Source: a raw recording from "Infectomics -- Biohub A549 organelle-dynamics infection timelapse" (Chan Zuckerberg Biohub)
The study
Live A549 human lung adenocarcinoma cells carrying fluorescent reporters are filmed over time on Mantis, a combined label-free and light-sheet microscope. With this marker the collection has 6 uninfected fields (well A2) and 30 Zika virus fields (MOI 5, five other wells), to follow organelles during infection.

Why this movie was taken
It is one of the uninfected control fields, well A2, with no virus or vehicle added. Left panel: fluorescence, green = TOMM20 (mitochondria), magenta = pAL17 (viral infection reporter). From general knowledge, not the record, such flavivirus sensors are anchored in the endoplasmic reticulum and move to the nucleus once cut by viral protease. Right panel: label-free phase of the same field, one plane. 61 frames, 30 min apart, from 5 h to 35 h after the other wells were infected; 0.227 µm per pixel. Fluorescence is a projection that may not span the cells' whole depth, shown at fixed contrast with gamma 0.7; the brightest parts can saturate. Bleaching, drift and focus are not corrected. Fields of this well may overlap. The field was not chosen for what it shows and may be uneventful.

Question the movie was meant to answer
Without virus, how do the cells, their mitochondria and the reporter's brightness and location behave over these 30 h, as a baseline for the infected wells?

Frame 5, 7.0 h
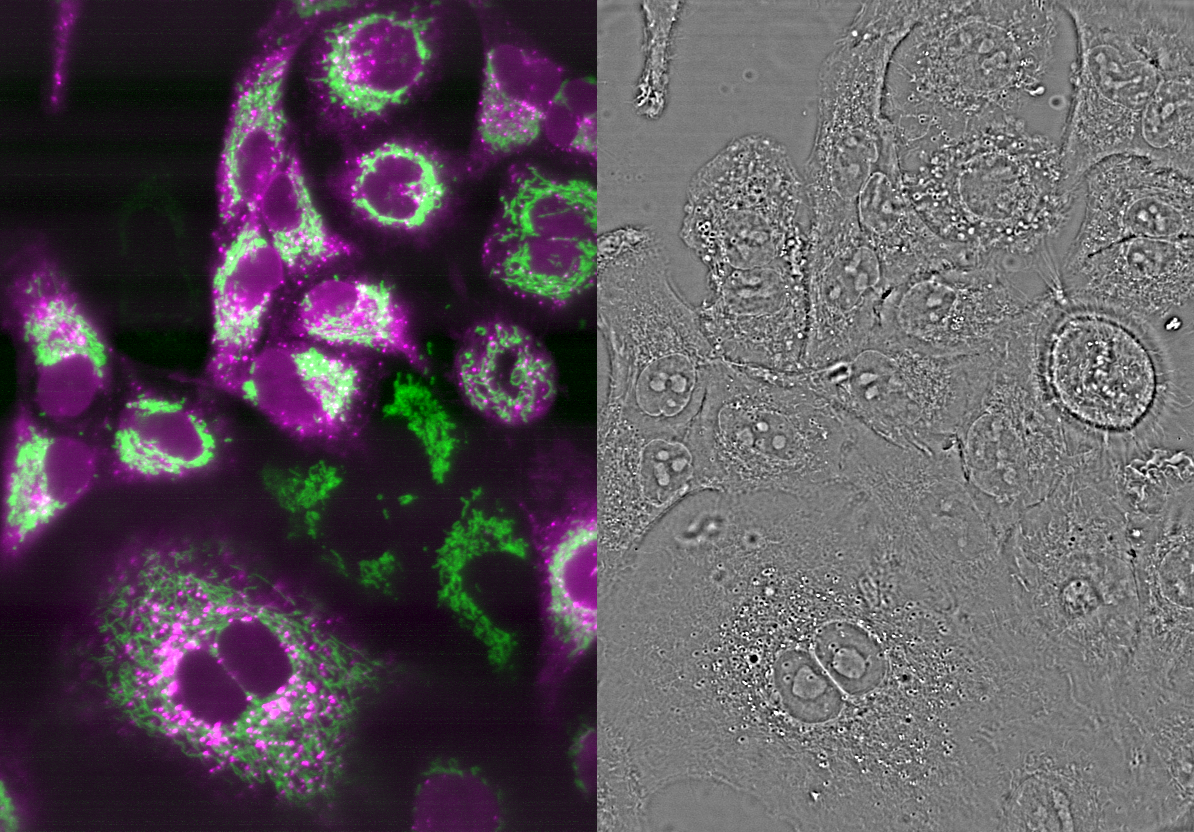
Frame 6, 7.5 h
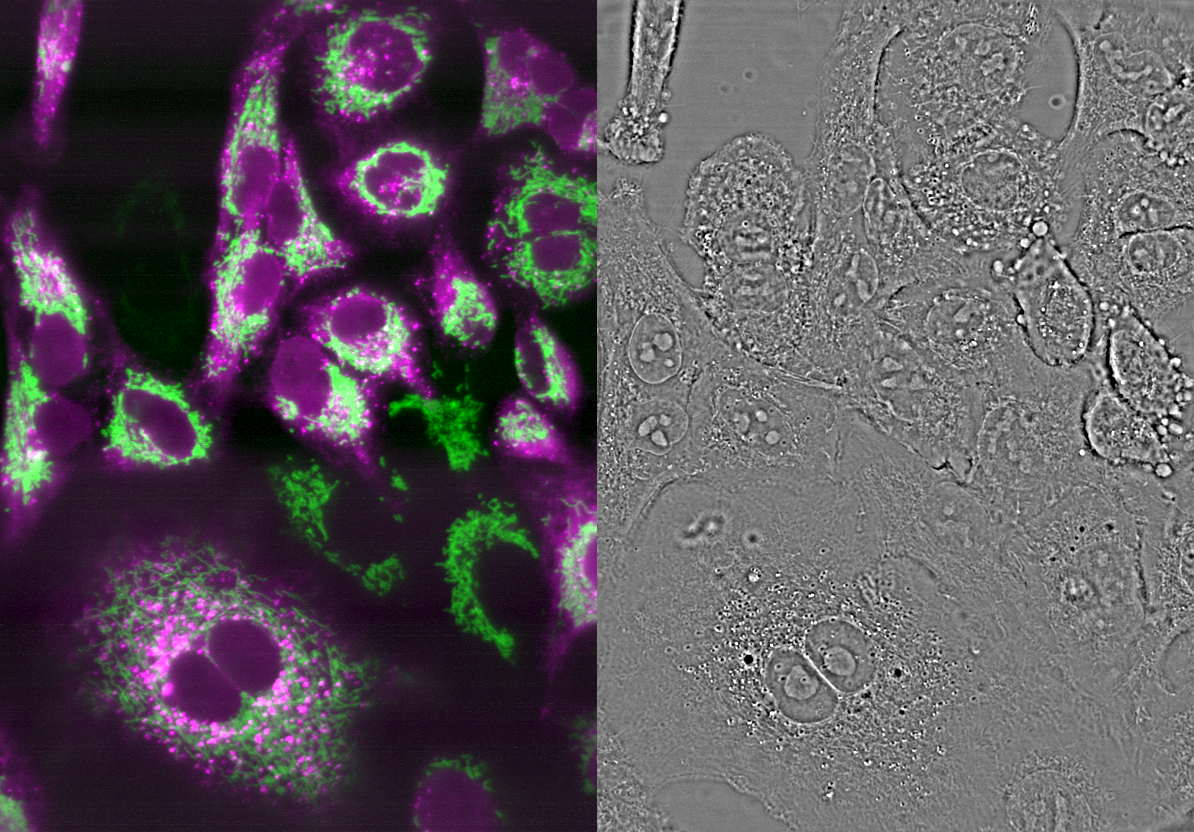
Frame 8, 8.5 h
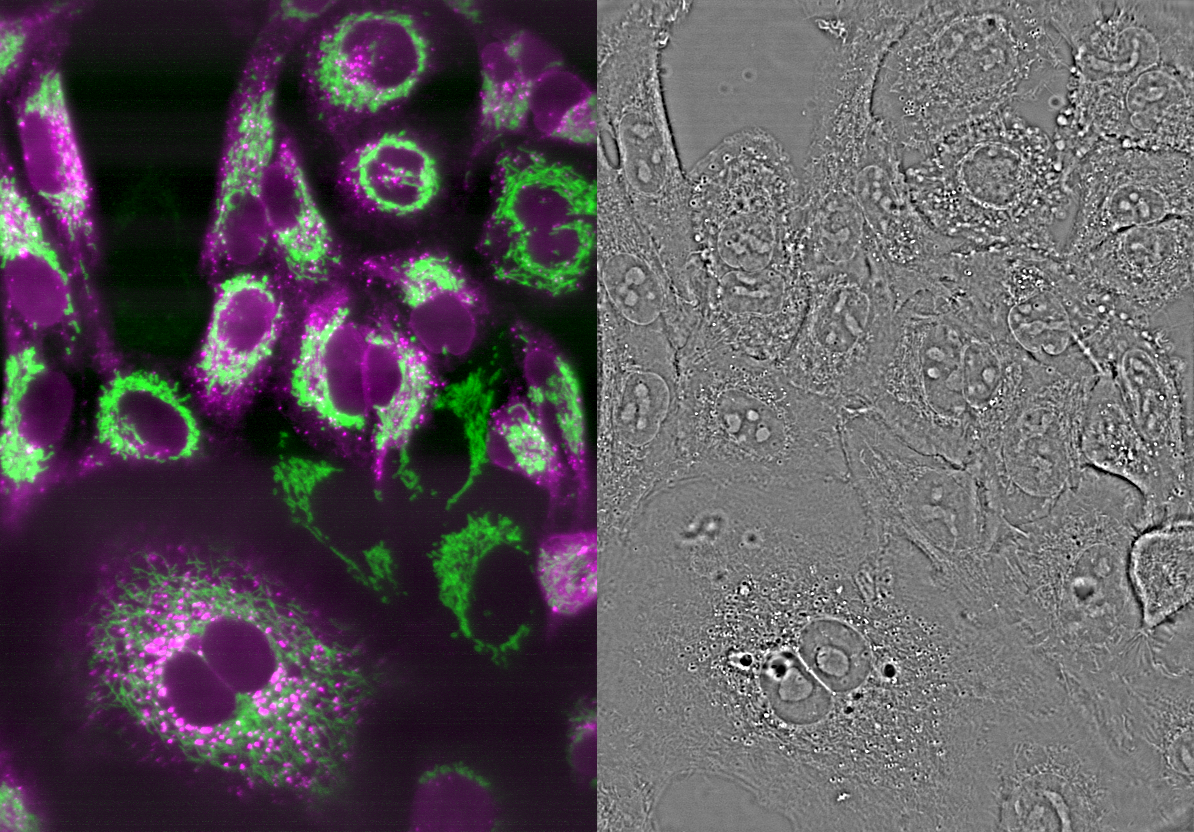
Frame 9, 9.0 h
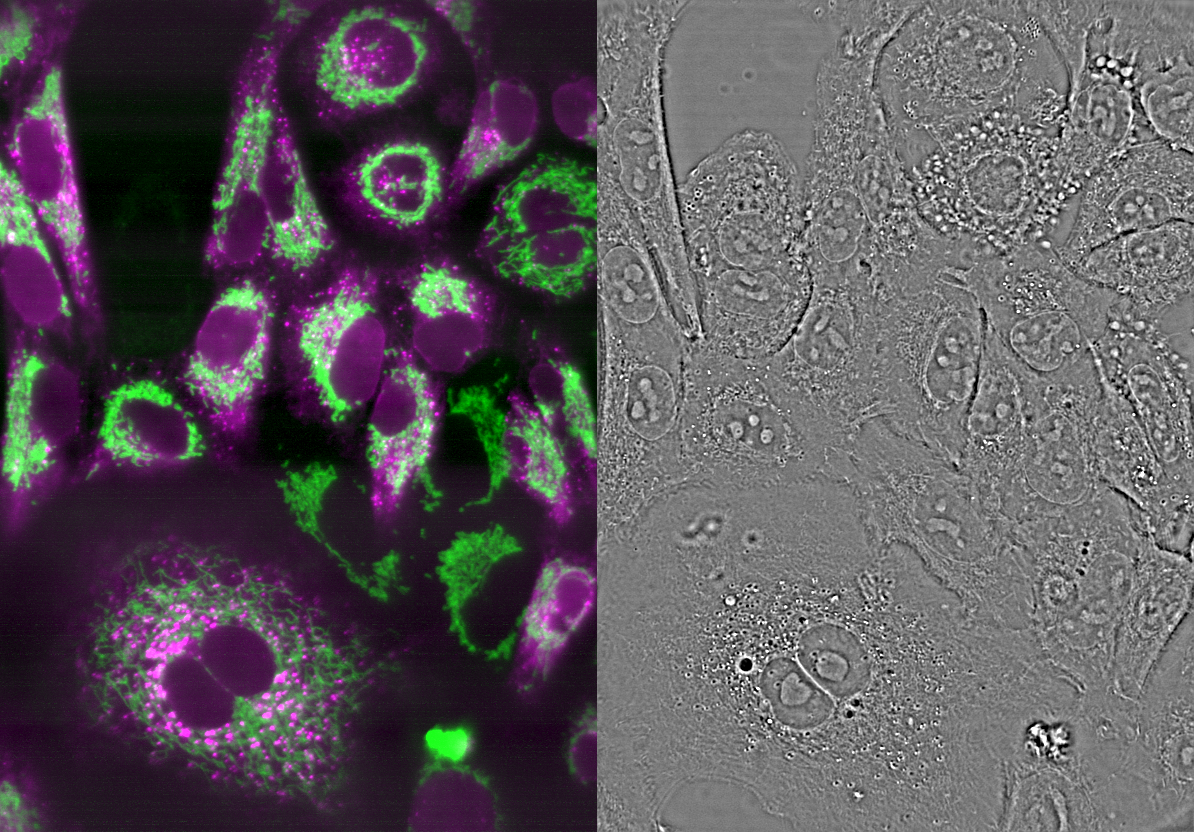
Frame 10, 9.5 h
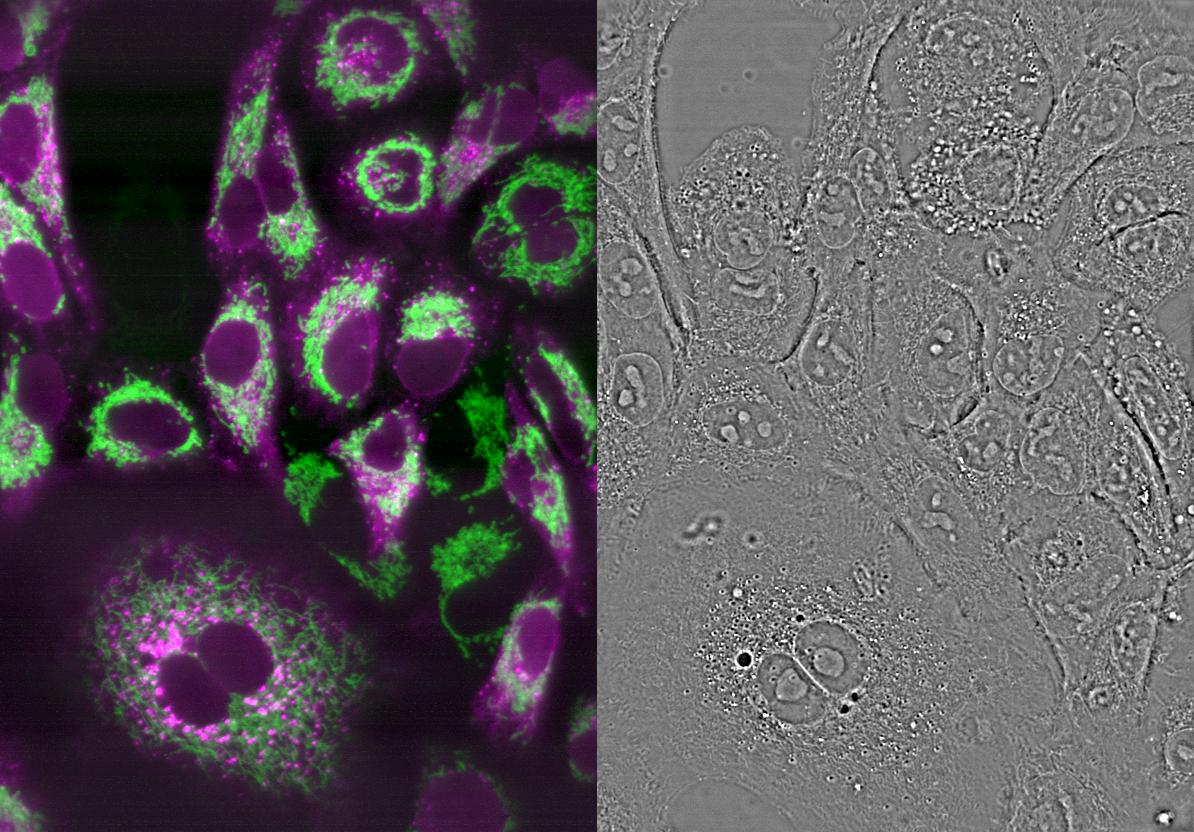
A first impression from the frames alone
Two separate waves of phase-dark globules in the non-dividing giant cell. Seen: a few dark globules appear beside the nuclei by about 7-8 h, enlarge to the largest seen by 12.5 h, and are mostly gone by 15-16 h. From about 28 h many smaller ones accumulate on all sides of the nuclei and persist to the end. Nucleoli are bright in the same plane, so fluid vacuoles fit better than dense lipid (inference). The waves differ in number, size and reversibility, so they may be two processes, such as transient macropinosome or endosome swelling followed by a late lysosomal, stress or senescence-like build-up. Nothing in the background explains them.

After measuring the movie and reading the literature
Fluid-like bubbles come and go in giant cell
In one very large, uninfected lung cancer cell with two nuclei, a few fluid-like bubbles grew over about four to five hours and then shrank or broke up, and about a day after filming began many smaller ones gathered, as they also did late on in some other uninfected cells.

The deciding tests, markers for fluid, lysosomes and lipid and an unilluminated well, cannot be run on this recording. Identity, cause and number of mechanisms are therefore untested. What is seen is one giant cell.

In that cell a small dark globule left of the nuclei at 6.5 h grows steadily from 1.6 to 5.2 µm by 12 h, falls to 3.2 µm at 13 h and is gone by 13.5 h. A second appears at about 9 h, reaches 4.5 µm at 13 h, breaks into two or three small bodies and fades by 15.5 h. Growth takes 4-5 h, loss 1-2.5 h, and the two are not synchronous.

The later build-up is real but less cleanly separate. No larger globule is counted at 15-17.5 h; one or two of about 2 µm are present in most frames from about 18 to 27 h; then the count climbs to 6-9 at 32.5-35 h. Of 14 tracked globules, 4 begin by 9.5 h, 2 at 19.5-22 h and 8 at 28 h or later; 6 of those 8 last to the end.

The image processing is unlikely to have made them. Phase is one plane and fluorescence a projection, yet all 14 tracked globules are holes in the mitochondrial image (0.27-0.84 against 0.92 at random), glass debris keeps its contrast, and an overlapping movie records one of them independently. A thickening cell could still inflate the late count. Dark contrast where nucleoli are bright suggests fluid (inference); lipid would also exclude the labels.

Other cells help only in part. Outside the giant cell, 24 persistent tracks in three independent areas of the same well include some dust and debris; none begins before 14 h and 22 begin at 17 h or later. So the late rise is shared, perhaps through light dose, medium ageing or crowding, whereas the early slow episode was found in no other cell. One other cell later shows a globule swelling from about 1.8 to 3.8 µm and declining. The confined early episode and its deeper reporter hole speak for two causes; bridging globules and the shared optical class speak against needing them.

The simplest account remains spontaneous swelling and shrinkage of endosome- or lysosome-type compartments. The nearest paper opened, PMC11599563, has visible vacuoles in 48% of control 3T3 cells and slow reversible ones under ionic stress; PMC9630563 describes macropinosome shrinkage with fragmentation, but in about 30 min. Only this time course in one giant A549 cell is left as new. The one Zika movie opened looks different, with far larger angular vacuoles. The record mentions none of this.

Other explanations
These overlap and do not sum to 100%.
1) Two distinct processes (transient macropinosomes, then lysosomal/stress/senescence-like build-up), 25%. For: size, number, persistence, and the early episode being confined to this cell while the late one is shared. Against: bridging globules, same contrast and mitochondrial exclusion, and a late-type cell elsewhere that also shows slow rise and fall.
2) Late rise contributed by light dose, medium ageing or crowding, 45% as a contributing cause. For: late-onset tracks in all 3 areas. Untested: no unilluminated or time-shifted well. Part of the trend may be detection, since phase texture increases with time (HF SD 21.3 to 25.4).
3) Lipid droplets with inverted contrast, 8%. For: lipid also excludes the labels. Against: nucleoli and debris keep normal sign; large globules vanish in 1-2.5 h.
4) Focus or objects above/below, 4% for the early episode; larger for the late count, as cells may thicken. Against: stable debris contrast and fluorescence holes.
5) Response to debris drifting over the cell at 5 and 8.5 h, 5%; the left globule was growing by 6.5 h.

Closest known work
PMC11599563 (opened, passages read), the nearest: watery vacuoles in 3T3, HeLa and chondrocytes under hypotonic or ion-depleted medium, low refractive index, mostly LAMP-1 positive, reversible. Its control buffer already had 48% of 3T3 cells with a visible vacuole and 6% with one over 2 µm. Same: slow growth over hours, reversibility, presence in controls. Differs: imposed stress, other cells. What is left as new here: only the time course in one unstimulated giant A549 cell.
PMC5342458 (opened, passages read): review; vacuolization can be spontaneous, transient or irreversible; SV40 gives a transient primary then an irreversible secondary phase. Differs: virus-driven, this cell is uninfected.
PMC9630563 (opened, passages read): macropinosomes shrink osmotically and fragment. Differs: immune cells, about 30 min against 4-5 h of growth here.
PMC9267113 (opened, passages read): drug-induced macropinosome-derived vacuoles in A549, ending in death.
PMC9203271 (abstract only): chloride exit drives macropinosome shrinkage.
PMC6199859 (abstract only): staurosporine-induced giant A549 cells; vacuoles not mentioned in the abstract.

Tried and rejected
Focus drift or duplicated frames as the cause of the early episode: rejected. Local-minimum diameters fail above about 3.5 µm because centres turn bright; replaced by ring fitting. The same limit breaks the left globule's blob track at frame 11. First tracking attempt crashed. Whole-field blob counts as a rate for other cells: rejected, as overlays include edges of dividing cells and debris; replaced by persistent tracks, which still include a fixed dust spot near y 204, x 142 seen in several movies, debris, and spots over nuclei. The fraction of cells with globules was not measured because cells were not segmented. A solitary large globule in other3 at frames 15-16 (12-12.5 h) lasted only one or two frames soon after its cell rounded, so it is not counted as a slow episode, though it is an early vacuole in another cell. My earlier view that both episodes are equally ordinary was narrowed after a check.

